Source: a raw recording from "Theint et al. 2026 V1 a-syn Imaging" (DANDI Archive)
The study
Lewy body dementias involve alpha-synuclein aggregates in cortical neurons and impaired visual perception. The authors inject primary visual cortex (V1) of Thy1-jRGECO1a mice with alpha-synuclein pre-formed fibrils, which seed aggregates, or a control solution, and image the awake mice through a cranial window over the following months.

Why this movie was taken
It is one of many recordings, of spontaneous activity or during visual stimulation, collected to compare neuronal activity. This head-fixed mouse views gratings 1 month after injection; the file does not say which injection it got. Protocol: gratings in one of 8 directions for 1 s, then 3 s gray, to the opposite eye; onset times and directions are not in the file. Left: jRGECO1a fluorescence in upper layers of V1, brighter when neurons and their processes fire; aggregates are not reported. Right: same field, dF/F against each pixel's 30th percentile, 0% black to +84% white; faint flickering grain is photon noise. Pixels 1.1 µm; 150 frames, about 0.4 s apart (4 raw frames averaged), 0 to 59.6 s, an excerpt of a longer recording. Frames are rigidly aligned; motion in depth remains and bleaching is uncorrected.

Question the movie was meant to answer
Which neurons in this field are active while gratings are shown, when, and how strongly?

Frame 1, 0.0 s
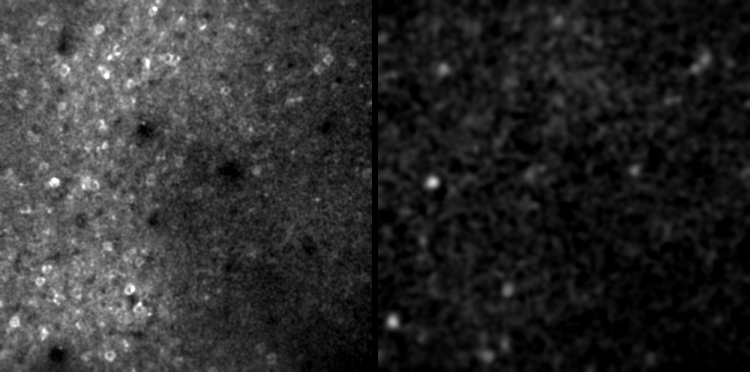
Upper-layer V1 of an awake mouse is sparsely active as the excerpt opens: only a handful of neurons stand above their own baselines. The Thy1 promoter drives jRGECO1a mainly in excitatory pyramidal cells, whose cell bodies appear as rings because the sensor is largely kept out of the nucleus. The haze between them is neuropil, the mesh of dendrites and axons, and the dark gaps are probably blood vessels.

In mouse V1, gratings drive neurons through retina and thalamus, and local circuits help shape their preference for particular directions. Spikes open voltage-gated calcium channels, and jRGECO1a brightens as it binds the calcium, then fades with a half-decay of about 0.11 to 0.18 s in anesthetized Thy1-jRGECO1a mice (PMC6181368), so a transient outlasts its spikes by only about one frame. The experiment asks which cells the gratings recruit, and whether seeded alpha-synuclein would alter that; this mouse's injection is unknown.

Now one soma at the left of the field has the strongest dF/F, with another near the lower-left corner and weaker ones scattered elsewhere, including a ring beside the lower-left vessel. Many bright rings show no dF/F signal, so their brightness reflects resting fluorescence, not current firing. The neuropil is about 6% above its baseline, a modest shared signal rather than silence. One frame cannot separate a grating response from spontaneous firing, and the dim lower-right region may hide weak activity.

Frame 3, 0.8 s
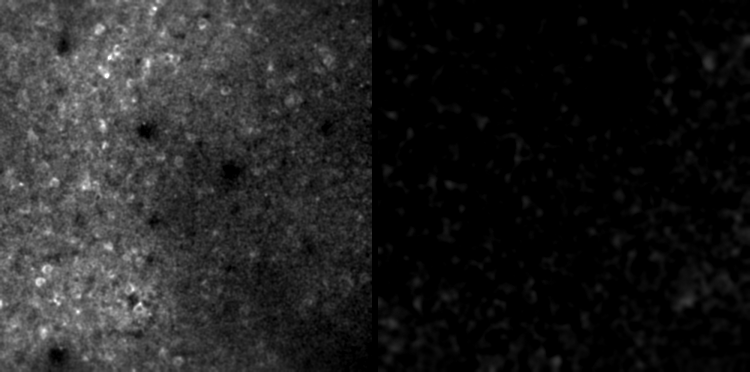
The small group of active neurons has gone quiet, and no new strong transient has replaced them. The leading soma at the left falls from about 67% above baseline to 36% at 0.4 s and 12% at 0.8 s, and the lower-left neuron drops faster. That is what the sensor shows once spiking stops, as pumps and exchangers clear calcium and jRGECO1a releases it; the slower fall of the leading soma leaves room for a few later spikes.

Calcium clearance is probably the whole explanation. The ring beside the lower-left vessel that disappears is itself one of the cells that was above baseline at 0.0 s, falling from about 36% to 4% within one frame. The pattern of the other resting cells is as well matched to the rest of the recording as before, so movement in depth is not needed to explain the lull.

The diffuse dF/F across the neuropil also falls, by about 9%, so the shared input or ongoing activity that had lifted it has ebbed together with the somata. Only faint patches remain toward the right, too weak to call firing. Without stimulus times, this lull cannot be assigned to gray.

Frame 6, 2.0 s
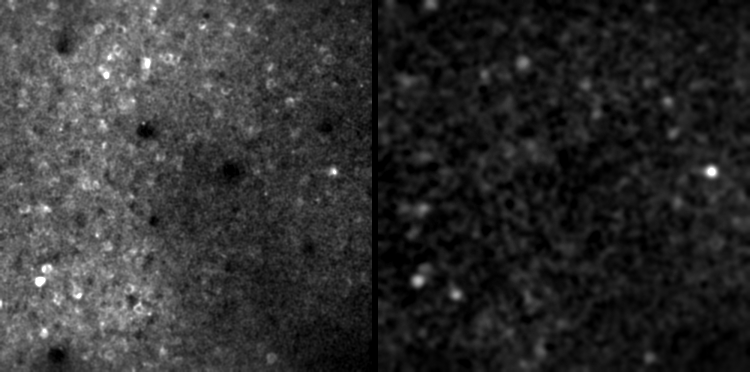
Firing resumes in this patch of V1, with a few neurons joining at different times over a shared rise of the neuropil. By 1.2 s a cell near the centre and one at the left show modest transients. The central one is already weakening at 1.6 s, when another left cell joins and a cell near the lower edge is briefly the strongest, and both early cells are near baseline by 2.0 s. At 2.0 s a compact source at the right jumps from near baseline to the strongest signal, about 140% above baseline. Two lower-left neurons and an upper one also rise. Such a step suggests a burst of spikes loading calcium faster than it is cleared; the source is only about 7 µm wide, so it may be the cap of a soma or a thick dendrite cut across.

The neuropil rises by more than 10% across the whole field between 0.8 and 1.6 s, so many dendrites and axons are recruited even though few somata are strong. In other layer 2/3 recordings the neuropil follows gratings more reliably than neighbouring somata (PMC5519560). The staggered onsets would fit a 1-s grating recruiting differently tuned cells, but a single episode fits spontaneous firing or arousal too.

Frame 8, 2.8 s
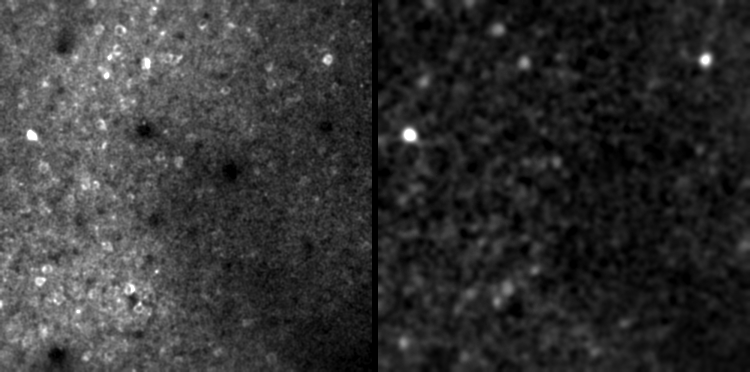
Firing passes to a different set of neurons rather than spreading to every soma in the patch. The right-hand source is already weaker at 2.4 s, while the upper cell and one lower-left cell strengthen and another left cell joins. By 2.8 s all but the upper cell are near baseline, and it is fading. Two somata that were near baseline at 2.4 s now dominate: one at the left, at the top of the dF/F scale, and one at the upper right, whose bright ring shows it is a cell body. Both roughly double their fluorescence within about 0.4 s, which probably reflects short spike bursts.

The right-hand source falls from about 106% above baseline to 26% in one frame, which two to three half-decays of the sensor would produce, so its spiking simply stopped. The lower-left cell likewise keeps its resting ring as its dF/F falls. A cell beside the lower-left vessel rises by nearly 40%; the vessel keeps its place and depth of shadow, so this is probably firing.

The neuropil stays about 10% up throughout, so these bursts sit on continuing shared activity. The turnover could reflect tuned responses to grating onset or offset, or spontaneous firing.

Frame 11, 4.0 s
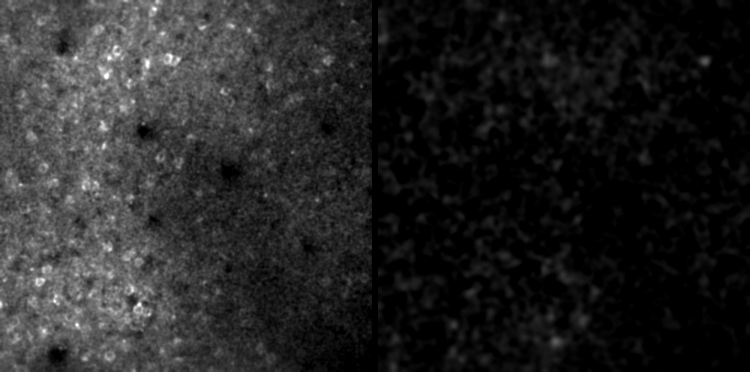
The neurons that dominated the last burst have mostly stopped firing, and this patch of V1 is in a second lull. The left and upper-right somata both stay strong at 3.2 s, so spiking probably continued or had only just ended. The left cell then drops steeply by 3.6 s and is gone at 4.0 s, while the upper-right cell fades more slowly and keeps a faint trace. The upper-right cell's later decay may mean it fired longer or loaded more calcium. A central cell rises modestly at 3.2 s and is nearly at baseline by 3.6 s.

The cell beside the lower-left vessel follows the same course: it is about 43% above baseline at 3.2 s and 13% at 3.6 s, so the disappearance of its bright ring is calcium clearance in a neuron that had fired with the other two. The remaining resting cells keep their pattern, so the focal plane has probably not shifted.

The neuropil's dF/F also sinks by 4.0 s, as in the first lull, which suggests less shared input. The roughly 1-s somatic episode, inside about 2 s of raised neuropil, could fit a grating, but one cycle and no stimulus times cannot establish that.

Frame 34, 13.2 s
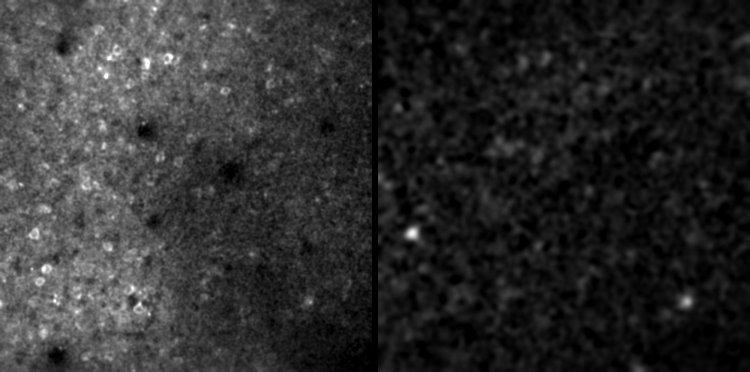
The patch now fires in bursts that return about every 4 s, the period of the grating cycle, so visual drive is a likely cause of part of this activity. The right-hand source fires again at 6.0 s and the left soma at 6.8 s, each 4.0 s after its first transient and in the same order. Between them a cell near the central vessel builds from 6.0 s and saturates the display at 6.8 to 7.2 s, the strongest transient of this stretch. The neuropil rises from 6.0 to 7.2 s and again from 9.6 to 11.2 s, with near-silence at about 8 s, so the shared activity also keeps roughly this rhythm.

Other groups take turns. A left soma and a lower-right cell fire together at 9.6 to 10.0 s, weakly joined by a central pair. Two cells near the upper edge and two beside the lower-left vessel peak together at 11.2 s and largely fade by 11.6 s. The left soma then returns at 12.4 s with a strong cell in the lower part of the field, and at 12.8 to 13.2 s with the lower-right cell. This 3.2-s repeat is shorter than the cycle, so common input, mutual excitation or spontaneous firing may contribute. Repeats at the same delay could still come from arousal tied to the trials.

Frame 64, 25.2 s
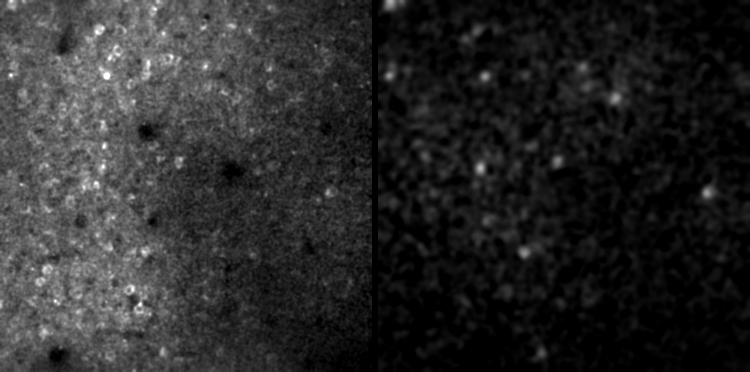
V1 runs through three large bursts, starting near 13.6, 17.2 and 21.6 s, with the neuropil falling between them. The 4-s grating rhythm is now clear. At 13.6 to 14.0 s a left soma, upper and upper-right cells and others fire together, and the neuropil climbs about 16% above baseline, its highest so far. The left soma saturates at 14.0 s, fires again at 17.6 s and weakly at 21.6 s, starting close to 4 s apart each time, while the cells around it vary. Such trial-to-trial differences would fit neurons tuned to different directions.

Each burst has a second wave about 1.2 s later, carried by different neurons. A vessel-side cell, the left soma of the 2.8-s episode and its upper-right partner fire at about 14.8 s; an upper cell saturates at 18.8 s. After near-silence at 22.4 s, that left soma, the upper-right cell, two vessel-side cells and a cell near the central vessel rise at 22.8 to 23.2 s with the neuropil. A delay close to the 1-s grating suggests onset and offset responses, though this is a guess.

The vessel-side cells fall steeply by 23.6 s while the left soma stays strong until then. A lower-left cell stays bright at 24.0 to 24.4 s, and the cell near the central vessel fires again at 24.4 to 24.8 s, off the rhythm. By 25.2 s a few other cells show modest transients.

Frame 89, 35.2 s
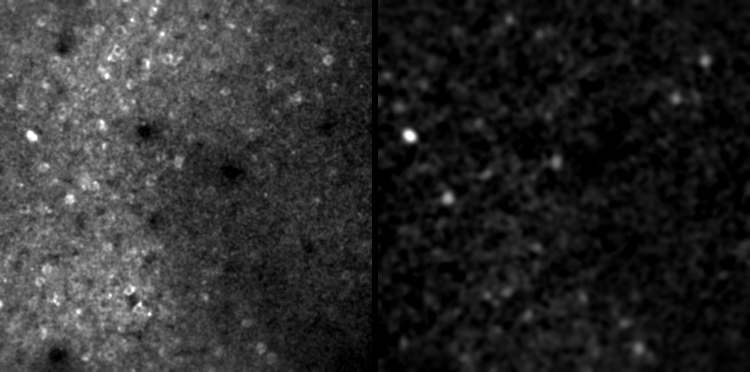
The patch reaches its strongest shared activity, drops into its deepest lull, and recovers, still close to the 4-s rhythm. A lower-left cell fires at 28.8 s and a left soma saturates at 29.6 s. The second wave follows at 30.8 s: an upper-right cell more than doubles its fluorescence, left-centre, central and lower-central cells fire with it, and the neuropil is about 17% above baseline. Most of this is gone by 31.6 s.

At 32.8 s nearly everything is below baseline, the neuropil by about 9%. The resting rings keep their usual pattern, so reduced shared activity is more likely than a depth shift; greater blood absorption could contribute.

A left-edge cell appears at 33.2 s, is strong from 34.0 to 34.4 s and fades as the left soma from 2.8 s saturates at 34.8 s together with the upper-right cell that fired with it then. The left soma doubles its resting fluorescence, as it did at 2.8 s. Its body looks filled rather than ring-shaped, probably because a large calcium load swamps the contrast with the nucleus. Firing of this same pair again suggests a shared preferred stimulus or common input. The central cell starts at 30.8 and 34.8 s, exactly one grating cycle apart, and a left-centre cell joins at 35.2 s.

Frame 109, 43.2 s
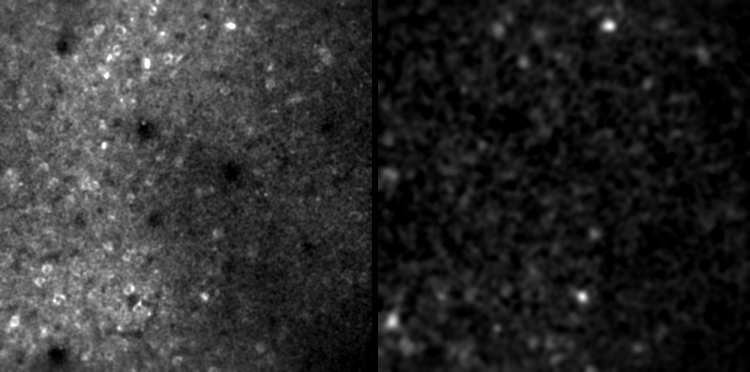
The patch keeps cycling between lulls and bursts, with different neurons leading each one. A left soma rises at 36.8 to 37.2 s, and at 38.0 s two upper cells fire strongly with a weaker neighbour. The central cell follows at 38.8 to 39.2 s, 4.0 s after its onset at 34.8 s, and stays above baseline at 39.6 s while the surrounding neuropil drops to baseline or below, so its transient is not just part of the field-wide swing. By 40.0 s it is quiet too. At 40.8 s about six scattered somata are bright together, but by 41.2 s only the one right of the central vessel stays strong, though the neuropil remains raised.

A left soma from that volley fades by 41.6 s and fires again at 42.0 to 42.4 s beside a neighbour. An upper soma saturates at 42.8 s, one cycle after its weaker transient at 38.8 s, and is weak at 43.2 s, a drop the sensor's decay can produce once spiking stops. Three other neurons now lead.

The central cell started at 30.8, 34.8 and 38.8 s but is silent at 42.8 to 43.2 s. A changed grating direction could explain that; so could variable or spontaneous firing. The 40.8-s volley comes about 0.8 s early for the rhythm of the earlier first waves, so it may not be stimulus-driven.

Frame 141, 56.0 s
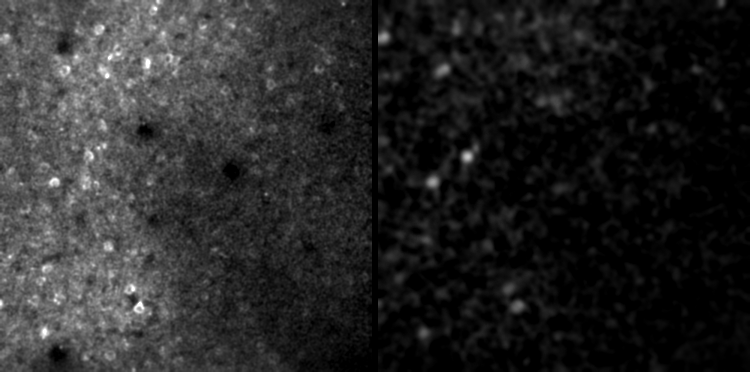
The patch fires strongly twice and weakly once between lulls, and some of the same neurons return on the grating rhythm. At 46.8 to 47.2 s the left soma and the upper-right cell are strong together again, three grating cycles after 34.8 s, with other left-hand cells and a raised neuropil. That the pair repeats after whole cycles favours a shared visual drive over chance. A weaker rise with a few modest cells follows at 50.8 to 51.2 s.

At 52.8 s almost everything, neuropil included, is at or below baseline, though the resting rings are unchanged. Reduced shared input is the simplest cause, with blood absorption a possible contributor; bleaching alone cannot explain it, because dF/F soon recovers.

Recovery starts in a left-hand cell at 53.2 s. A left-centre pair joins at 54.0 s and peaks at 54.4 s, with timing that suggests common input or mutual excitation. At 54.8 s an upper cell saturates with another near the upper edge, the left soma fires more weakly, and the neuropil is about 13% above baseline. By 55.2 s only a trace of the pair remains, consistent with calcium clearance after a short burst, while the upper cell persists. That cell has largely faded by 56.0 s, when two other left-hand somata lead. The sequence within about 2.4 s would fit a grating's onset and offset.

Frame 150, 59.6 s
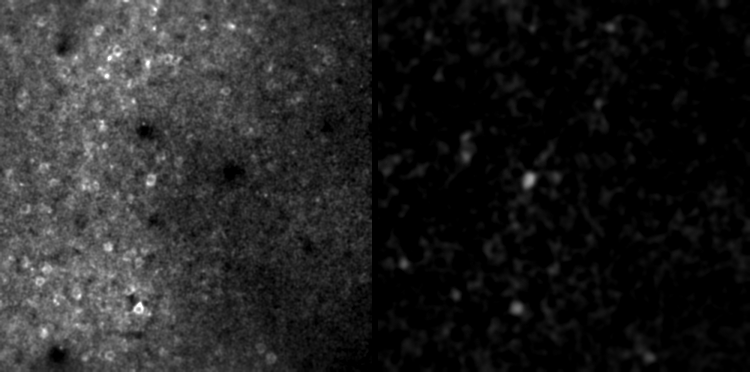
V1 completes one more lull-then-burst cycle, and the excerpt ends with firing reduced to about one clearly active neuron. By 56.4 s the neuropil has sunk below baseline, and at 56.8 s only one lower-left soma stands out. The neuropil recovers at 57.2 s as an upper-right cell rises, and by 57.6 s four widely spaced somata are strongly bright together. The left and lower ones also fired together at 14.0 and 40.8 s, so they may share a visual preference or input.

Two of the four, upper and upper-right, have largely faded by 58.4 s. The left soma stays strong and the lower one keeps a moderate signal, so they probably fired longer or loaded more calcium. A cell between the two central vessels is weak at 58.4 s, leads at 59.2 s and is still the brightest at 59.6 s. It follows the others by about 1.6 s, as in the earlier two-wave bursts.

Across the minute these bursts and the neuropil have kept the 4-s period of the gratings, so much of the activity is probably stimulus-locked. Without onset times and directions, the movie still cannot say which transient belongs to which grating, or rule out spontaneous firing in any one cell.

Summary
Upper-layer V1 in this awake mouse is sparsely active, but its activity keeps time: bursts of pyramidal neurons and neuropil return about every 4 s, the period of the grating cycle. Gratings reach these cells through retina, thalamus and local circuits. Spikes admit calcium, jRGECO1a brightens, and the signal fades within a few hundred milliseconds as calcium is cleared.

On average the neuropil is low for about half of each 4-s cycle, rises, and peaks about 11% above its mean before falling again. Different somata carry two waves about 1.2 s apart. A left soma and an upper-right soma lead the second wave together at 2.8, 14.8, 22.8, 34.8 and 46.8 s, all whole multiples of 4 s apart. A left-centre soma leads the first wave near 13.6, 17.6, 21.6 and 29.6 s. The widest bursts are at 14.0, 17.6–18.0, 22.8–23.2, 30.8, 54.8 and 57.6–58.0 s; deep lulls come at 32.8 and 52.8 s, and about one clearly active neuron remains at 59.6 s.

Most transients last about a second or less, and some cells re-engage cycles later. Resting cells keep their pattern through bursts and lulls, so depth motion explains little of this.

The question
Largely, for which somata are active and when: for example left and upper-right cells at 2.8 s, a central cell at 6.8–7.2 s, left and lower-right cells at 13.2 s, upper, lower-central and lower-left cells at 43.2 s, and a cell between the central vessels at 59.6 s.

The timing also supports visual drive. About 38% of the variance in mean fluorescence follows a 4-s rhythm, against 2–3% in two recordings of this mouse before a black screen, and somatic firing onsets cluster within the cycle here but not there. Trial-locked arousal or movement could contribute, and without onset times or directions no tuning can be measured and no single transient assigned to a grating.

Strength is only relative. The largest transients exceed the +84% display limit, though several cells more than double their resting fluorescence, and the dim lower right may hide activity. One mouse with an unknown injection says nothing about alpha-synuclein's effect.

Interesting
1. The two waves in each cycle could be responses to grating onset and offset, since their spacing is close to the 1-s grating. Confidence is high for the 4-s locking in this movie and low for this reading; two recordings of other mice viewing gratings showed weaker 4-s rhythms in mean fluorescence. Align to recorded onsets and vary the grating's duration.

2. Many bright resting rings stay quiet: about two-thirds of the cells that stand out at rest in the brighter left half never fire strongly. Untuned or silent cells would explain this, and jRGECO1a that accumulates in lysosomes brightens a cell without responding well (PMC4846379). Confidence is high for the pattern, low for its cause; test with more directions and cell-attached recording.

3. The left and upper-right pair fires together in most of its strong events (correlation 0.8), skipping some cycles. A shared preferred direction or a recurring ensemble could explain this. Confidence is moderate for a real association, low for its cause; test with stimulus directions, longer recordings, and pupil and running tracking.

